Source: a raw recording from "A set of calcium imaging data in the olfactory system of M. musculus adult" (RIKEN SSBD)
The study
The authors use two-photon calcium imaging in living adult mice at several stages of the olfactory system (sensory neurons, their axon terminals in glomeruli, mitral/tufted cells) to compare activity during nasal airflow and during odors at several dilutions.

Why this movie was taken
It is one odor trial of many in that collection, not chosen for its content. The mouse is tracheotomized, with artificial sniffing, one cycle per 0.6 s (inferred). The signal is GCaMP3 (brighter when calcium rises) in mitral/tufted cells, inferred to be dendrites in glomeruli. Odor: guaiacol 1:1000 (inferred from the file label) for 12 s; onset at about 55 s is inferred, not recorded, and no sniff trace is given. Both panels show the same 497 x 24 µm strip. Top: fluorescence. Bottom: dF/F against the mean of 48-53 s, blurred (black no change, red +30%, yellow +80%, white +150% or more, blue -25%, cyan -50%). Frames are 0.106 s apart, each the mean of 3 scans, covering 48.0-75.9 s of an 81 s recording. No motion or bleaching correction.

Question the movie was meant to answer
Does mitral/tufted cell calcium change during guaiacol exposure, where along the strip, and with what timing relative to the odor and the sniff cycle?

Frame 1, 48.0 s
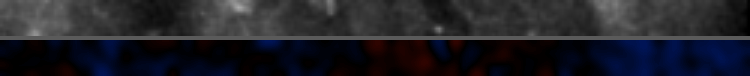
Mitral and tufted cells are the output neurons of the olfactory bulb. Each typically sends one apical dendrite into a single glomerulus, where its tuft receives glutamate from sensory axons that share one odorant receptor. Periglomerular and short-axon cells shape that input locally, and granule cells inhibit the lateral dendrites deeper down. Tuft calcium, read by GCaMP3, therefore combines synaptic drive with back-propagating spikes, smoothed by the indicator's decay. Because the mouse breathes through a tracheotomy, nasal airflow is set by the pump. In other work, airflow alone can pace these cells, at least partly because sensory neurons are mechanosensitive (PMC7378796). Guaiacol should add receptor-specific excitation in some glomeruli and perhaps inhibition in others.

The network is now before odor, with airflow presumably cycling. Broad patches of brighter neuropil separated by darker gaps are probably dendritic tufts of several glomeruli: one at the near end, one in a mid-strip stretch, a dimmer stretch beyond a darker gap, and a sharply bordered one at the far end. Small bright spots may be dendrites or cell bodies cut in cross-section. Calcium lies within about 2% of the baseline mean everywhere except at the far end, where it is about 5% below. That offset could reflect sniff phase, spontaneous activity, or slight tissue movement; one frame cannot separate them.

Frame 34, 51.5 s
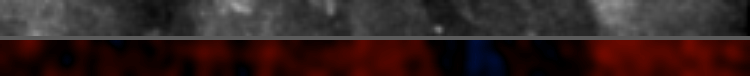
Before the inferred odor onset, the mitral/tufted tufts in the far-end compartment are already being driven rhythmically, once per sniff. GCaMP3 there swings between about 10% below and 10-12% above the mean every 0.6 s, six times between 48.0 and 51.5 s. The whole compartment brightens and dims together and the swing stops at its border: neuropil of the neighboring stretch changes by less than about 2%. That fits a glomerulus whose sensory axons respond to each pulse of clean air, perhaps through mechanosensitivity, as reported for sensory neurons in other work (PMC7378796).

The mid-strip tufts pulse at the same rate and nearly the same phase, but only by about 4-5% either way, and the near end barely moves. Glomeruli therefore differ in how strongly airflow drives them. Pulsatile tissue movement could also follow the pump, but the small bright spot beside the gap keeps its place and nearly its brightness, so movement is an unlikely main cause. The wider brightening at 51.5 s, which leaves the stretch beyond the gap unchanged, is an upstroke of this rhythm.

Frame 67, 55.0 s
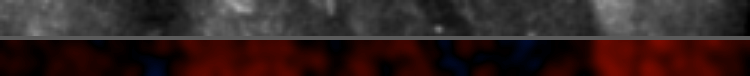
Airflow continues to pace the mitral/tufted tufts of the far-end compartment, with no sign of odor yet. GCaMP3 there keeps swinging from about 10% below to 10-13% above the mean every 0.6 s, with unchanged size and timing through 55.0 s, when it sits near the top of a pulse. Nothing accumulates from sniff to sniff, so each pulse of input has largely ended, and tuft calcium recovered, before the next arrives.

The mid-strip tufts follow the same beat weakly, reaching 5-8% on the upstrokes, while the near end and the stretch beyond the gap stay within about 5% of baseline. The regularity points to the pump rather than to spontaneous network activity. It is probably weak sensory drive from each clean-air pulse, stronger in some glomeruli than in others. This steady rhythm is the internal control against which an odor response should be judged.

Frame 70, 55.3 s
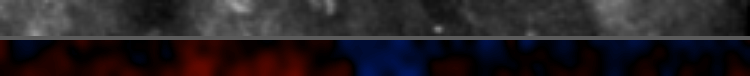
The mitral/tufted tufts in the far-end compartment are completing one airflow cycle. GCaMP3 falls from about 10% above the mean at 55.0 s to 7% at 55.1 s and about 1% below it at 55.2 and 55.3 s. This is the same downstroke that has followed each earlier pulse, so sensory drive is probably waning between airflow pulses, perhaps helped by local inhibition. The trough is shallower than the usual 10% dip, within one cycle that may be ordinary variation.

The mid-strip tufts dip to about 1% at 55.2 s and sit near 6% at 55.3 s, while the neuropil of the gap falls about 5% below its mean. These are within the range already seen in single frames. The stretch beyond the gap stays at baseline. No clear guaiacol response is evident yet.

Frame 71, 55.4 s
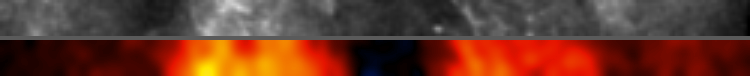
Mitral/tufted tufts in two separate stretches of the strip are now strongly activated, most likely by the first guaiacol-laden airflow pulse. Within one 0.1 s frame, GCaMP3 in the mid-strip neuropil jumps from about 6% to an average of 55% above baseline, up to about 80% locally. The stretch beyond the dark gap goes from baseline to about 35%, and thin processes, probably dendrites, stand out along its near edge. Both exceed every earlier fluctuation.

The gap between them stays near baseline. The near end rises only about 5% and the far end about 12%, so calcium increases compartment by compartment, which argues against a uniform brightness change. Probably these are two or more glomeruli whose receptors bind guaiacol, with synchronized sensory axons releasing glutamate and driving spikes in the tufts.

The rise comes just as the far end begins its next airflow-paced upstroke, on time with the earlier beat. Odor is therefore probably carried in by a regular inhalation rather than by an unusually timed one. The stretch beyond the gap had ignored clean air, which makes a stronger airflow response a poor explanation. A single frame cannot yet exclude a focal shift.

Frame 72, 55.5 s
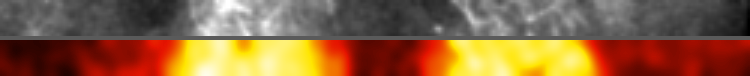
The mitral/tufted tufts in both activated glomerular stretches are still gaining calcium, as expected while sensory axons keep releasing glutamate and the output cells fire. In one more 0.1 s frame, GCaMP3 climbs to roughly 90-140% above baseline in the mid-strip neuropil and about 80-120% beyond the gap. The second stretch started lower but has almost caught up, probably because its input arrived slightly later or built more slowly. Its branching processes, likely dendrites, now stand out along their length.

This second consecutive rise makes a one-frame artifact unlikely, and the small bright spot beside the gap holds its place, which argues against sideways movement, though not against a focal shift. The gap rises only to about 10-20%, and the ends stay near 10-30%. That weak signal could be light from out-of-focus active dendrites or modest local drive. Guaiacol remains the likeliest cause, but less than one sniff cycle of response has been seen.

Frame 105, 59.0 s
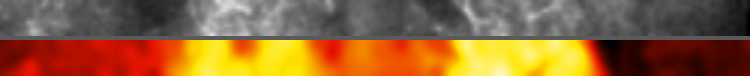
The mitral/tufted tufts now answer every sniff of guaiacol with a calcium pulse riding on a sustained elevation. Across six cycles (55.4-59.0 s), GCaMP3 in the mid-strip stretch peaks every 0.6 s at about 120-137% above baseline and sinks to 65-90% between. The stretch beyond the gap peaks at 123-144% and sinks to 85-96%. The two pulse together, in the phase of the earlier clean-air rhythm, so bursts of sensory input at each inhalation probably drive both. Both peak on the second sniff, near 56.2 s; the mid-strip then eases by about a tenth and the second stretch less. Adaptation of sensory neurons or local inhibition could cause this, and its unevenness argues against simple bleaching.

The gap rises to about 40% at 55.8 s and 65% at 56.5 s, then declines to 40-50% by 59.0 s. Its pulses crest roughly 0.3 s after its neighbors', so out-of-focus light from them cannot explain it. It probably holds tufts with slower or later input.

The far end rises to almost 30% at 56.2 s, then sinks over successive sniffs toward about 8-12% while still pulsing. That decline suggests weak odor drive that adapts, or growing inhibition. The near end stays near 15-20%.

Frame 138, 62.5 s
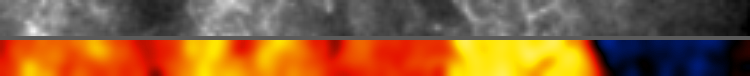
Guaiacol recruits another glomerulus slowly, while the two early responders keep pulsing. Mitral/tufted tufts of the near-end compartment climb from about 22% above baseline at 59.0 s to about 48% by 61.3-61.5 s and then level off; a small bright spot, perhaps a dendrite or cell body, reaches 65-70%. The climb takes several sniffs and carries small ripples that crest about 0.3 s after the strong responders. Slowly facilitating input has been reported in other glomeruli, at the level of glutamate release onto these cells (PMC8059884). Weak sensory input that builds over sniffs would fit; gradual relief from inhibition is an alternative.

The mid-strip stretch swings between about 60 and 115% and the stretch beyond the gap between about 80 and 137% in each cycle. Their cycle averages stay near 90% and 110-115%, so sensory drive to both is well maintained, with little adaptation. The gap settles near 35-45%.

The far end keeps its sniff rhythm. Its cycle average falls from about 9% to 5% above baseline, with only the troughs dipping 3-5% below. This is loss of an early weak excitation rather than clear suppression.

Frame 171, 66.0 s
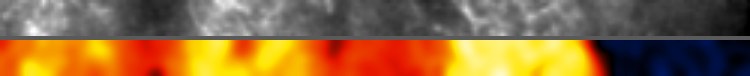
The guaiacol response holds its spatial pattern, and the output neurons follow the sniff cycle. In every 0.6 s cycle from 62.5 to 66.0 s, mitral/tufted tufts beyond the gap swing between about 75-85% and 123-132% above baseline, and the mid-strip tufts between 55-60% and 104-112%. Both peak at the same moment, so inhalation probably delivers a burst of synchronous sensory input, and calcium falls substantially in the roughly 0.3 s before the next. The elevation that remains between pulses is either continued firing or incomplete calcium clearance.

Cycle averages slip only slightly, from about 85 to 81% mid-strip and from 108 to 102% beyond the gap. Such slow, mild decline fits adaptation; in other work, habituation to long odor exposure arose mainly in the sensory neurons (PMC4585128). The near end creeps up from about 50 to 55% and the gap stays near 30-35%.

The far end keeps beating in nearly the same phase, but its cycle average has sunk to baseline, with peaks of 7-10% and troughs 7-10% below. Its swing is somewhat smaller than before odor. Guaiacol-evoked inhibition could damp its airflow drive, but weaker sensory input would look the same.

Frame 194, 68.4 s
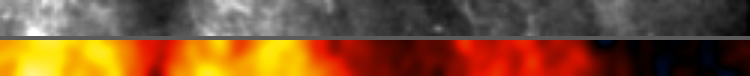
The guaiacol response is breaking up glomerulus by glomerulus, most likely because odor is leaving the nose (inferred offset near 67 s). The last full pulse comes at 67.0 s, the twentieth since onset, which matches a 12 s exposure at one sniff per 0.6 s. Mitral/tufted tufts beyond the gap then manage only a small bump near 67.5 s (about 75% above baseline) and fall to 39% at 68.0 s and 27% at 68.4 s. Sensory drive there has probably failed, leaving calcium clearance and GCaMP3 decay.

The mid-strip tufts collapse first, from about 100% to 31% at 67.8 s, and then climb back to 68% by 68.4 s. Over the same second the near-end tufts jump from about 55 to 80%, and the gap rises briefly from 30 to 45% before falling to 15%. A rise as odor leaves could be release from inhibition by the strongly driven glomeruli. Alternatively, falling concentration could favor these cells, since some mitral/tufted glomeruli respond non-monotonically to concentration (PMC11908152).

The far end regains strength: its sniff pulses grow from peaks near 8% to 15% at 67.6 s and 22% at 68.2 s, which suggests that odor had been holding its airflow response down.

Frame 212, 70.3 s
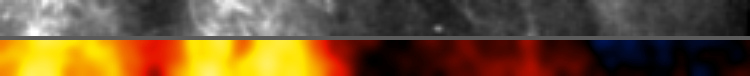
With guaiacol drive gone from the strongest responders, the far-end tufts beat strongly with the sniff cycle. In this mitral/tufted neuropil, GCaMP3 peaks at 25-31% above baseline every 0.6 s, with troughs rising from about 6% below it to near baseline. These swings are clearly larger than the roughly 10% either way before odor. Airflow-driven sensory input, freed from guaiacol-evoked inhibition, could cause this; a rebound in excitability or faint lingering odor is also possible. Neuropil just across the border ripples by only about 3% either way, which makes pulsatile movement a poor explanation.

Tufts beyond the gap decay from about 27 to 16%, and the gap from 15 to 7%, as expected if their sensory drive has ended. The mid-strip tufts instead keep climbing, from 68% to 92% at 69.8 s, then ease to about 78%. Their sniff ripple is now small and crests about a quarter second before the far end's, whereas during odor the two crested together. Their late excitation therefore seems to have another source or timing than the odor pulses, perhaps slower sensory input or local excitation. The near end holds near 71-81%. Persistence seconds past the inferred offset exceeds indicator decay.

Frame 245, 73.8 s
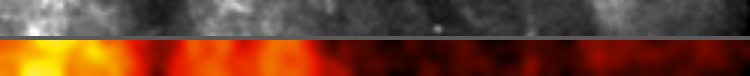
The late excitation is now waning in the mid-strip glomerulus, while the near-end compartment outlasts it. Averaged over sniffs, mid-strip mitral/tufted calcium declines steadily from about 77% above baseline at 70.5 s to 67% near 71.8 s, 55% near 73 s and about 45% by 73.8 s, with ripples at the sniff rate of roughly 7% either way. Such a gradual fall fits odor slowly clearing from the mucosa, or a fading of local excitation, rather than abrupt inhibition. The near-end tufts stay near 75% until about 71.8 s and slip to about 67%, consistent with lingering receptor drive or local excitation there. Glutamate input that decays slowly after odor has been seen in other glomeruli (PMC8059884).

The far end continues its steady rhythm, from about baseline to 30-33% above it in every 0.6 s cycle, without growing or fading. Its airflow response has therefore settled at a higher level than before odor. Tufts beyond the gap fall from about 15 to 9% and the gap stays near 5-9%, so their responses have essentially ended.

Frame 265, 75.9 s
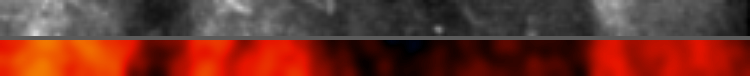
The far-end mitral/tufted tufts remain paced by nasal airflow while the late excitation fades in both remaining glomeruli. Far-end GCaMP3 rises to about 29-32% above baseline and returns to it in every 0.6 s cycle, in the same phase as before. Tufts just across the border change by only a few percent, so the rhythm belongs to this compartment and is most simply explained by airflow-driven sensory input, mechanosensory or otherwise. Pulsatile movement alone should not respect a glomerular border so well.

The mid-strip tufts tend the opposite way, cresting about a quarter second before the far end, or equivalently a third of a second after the previous far-end pulse. Different sensory latencies, a different mix of mitral and tufted dendrites, or local inhibition could cause this.

Over this interval mid-strip calcium falls from about 45% to 30-35%, and the near end from about 65% to 43% in the last frame. The late-recruited glomerulus is therefore losing its drive too, probably as odor clears, but neither has returned to baseline by the last frame. The stretch beyond the gap and the gap itself are within about 8% of baseline.

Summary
Mitral and tufted cells carry odor information out of the olfactory bulb. Each typically sends an apical tuft into one glomerulus, where axons sharing one odorant receptor excite it and local interneurons shape its output. GCaMP3 reports the resulting tuft calcium. From the first second, the far-end tufts pulse by about 10% either way every 0.6 s, probably with each clean-air sniff, and the mid-strip tufts do so faintly. From 55.4 s, calcium rises abruptly in the mid-strip compartment and in the one beyond the gap, probably because guaiacol-bound receptors drive their inputs. For twenty sniffs both pulse on a sustained elevation (about 50-137% and 72-144% above baseline), peaking on the second sniff and adapting mildly. The gap peaks at 65% near 56.5 s, and the near end builds slowly to about 48% by 61.5 s. The far end rises to almost 30%, then returns to baseline while still pulsing. The last full odor pulse is at 67.0 s. The second stretch then fades, the mid-strip dips to 31% and rebounds to 92%, the near end jumps to about 80%, and the far-end pulses grow to about 30%. Mid-strip and near-end tufts are still raised at 75.9 s.

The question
The movie answers this largely. Calcium clearly changes around the inferred guaiacol exposure: compare 55.3 s with 55.5 and 59.0 s. The strongest rises are in the mid-strip stretch and the one beyond the gap, with weaker recruitment of the gap, late recruitment of the near end, and a small, transient rise at the far end without net suppression. Sniff timing is clear although no sniff trace is given: a 0.60 s rhythm runs through the whole movie. The two strong responders peak in nearly the phase of the clean-air rhythm, while the gap and near end crest about 0.3 s later. Onset falls on an expected upstroke, and twenty pulses match 12 s. Three further guaiacol trials of this field show the same sequence. Onset and offset are still inferred, so true latency is unknown, and there is no odor-free trial. The unchanged beat at onset argues against altered sniff timing, and compartment borders and stable landmarks argue against movement.

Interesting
1. The near-end glomerulus is recruited over seconds and jumps again as odor leaves, just when the mid-strip glomerulus dips and rebounds. Release from inhibition, lingering odor, or a preference for lower concentration could explain this. The timing is clear and repeats across trials; the cause is uncertain. Imaging sensory axon terminals in the same glomeruli, with a measured odor trace, would separate input from local circuitry.

2. The far-end airflow pulses shrink by about a quarter during guaiacol and afterwards become about 50% larger than before it. Lateral inhibition may mask airflow-driven input, but reduced sensory input is equally possible: in other work, suppression of these cells was nearly always accompanied by less glutamate input (PMC8059884). The change is clear, the mechanism not. Changed pump rates, glutamate imaging and local GABA receptor block would test this.

3. The mid-strip tufts pulse in step with the far end during odor, but afterwards crest about a quarter second before it, with a much smaller ripple, while the tufts beyond the gap simply fade. The late mid-strip excitation may therefore come from slower sensory input or local circuits. The shift repeats across trials; simultaneous airflow recording would fix its true latency.

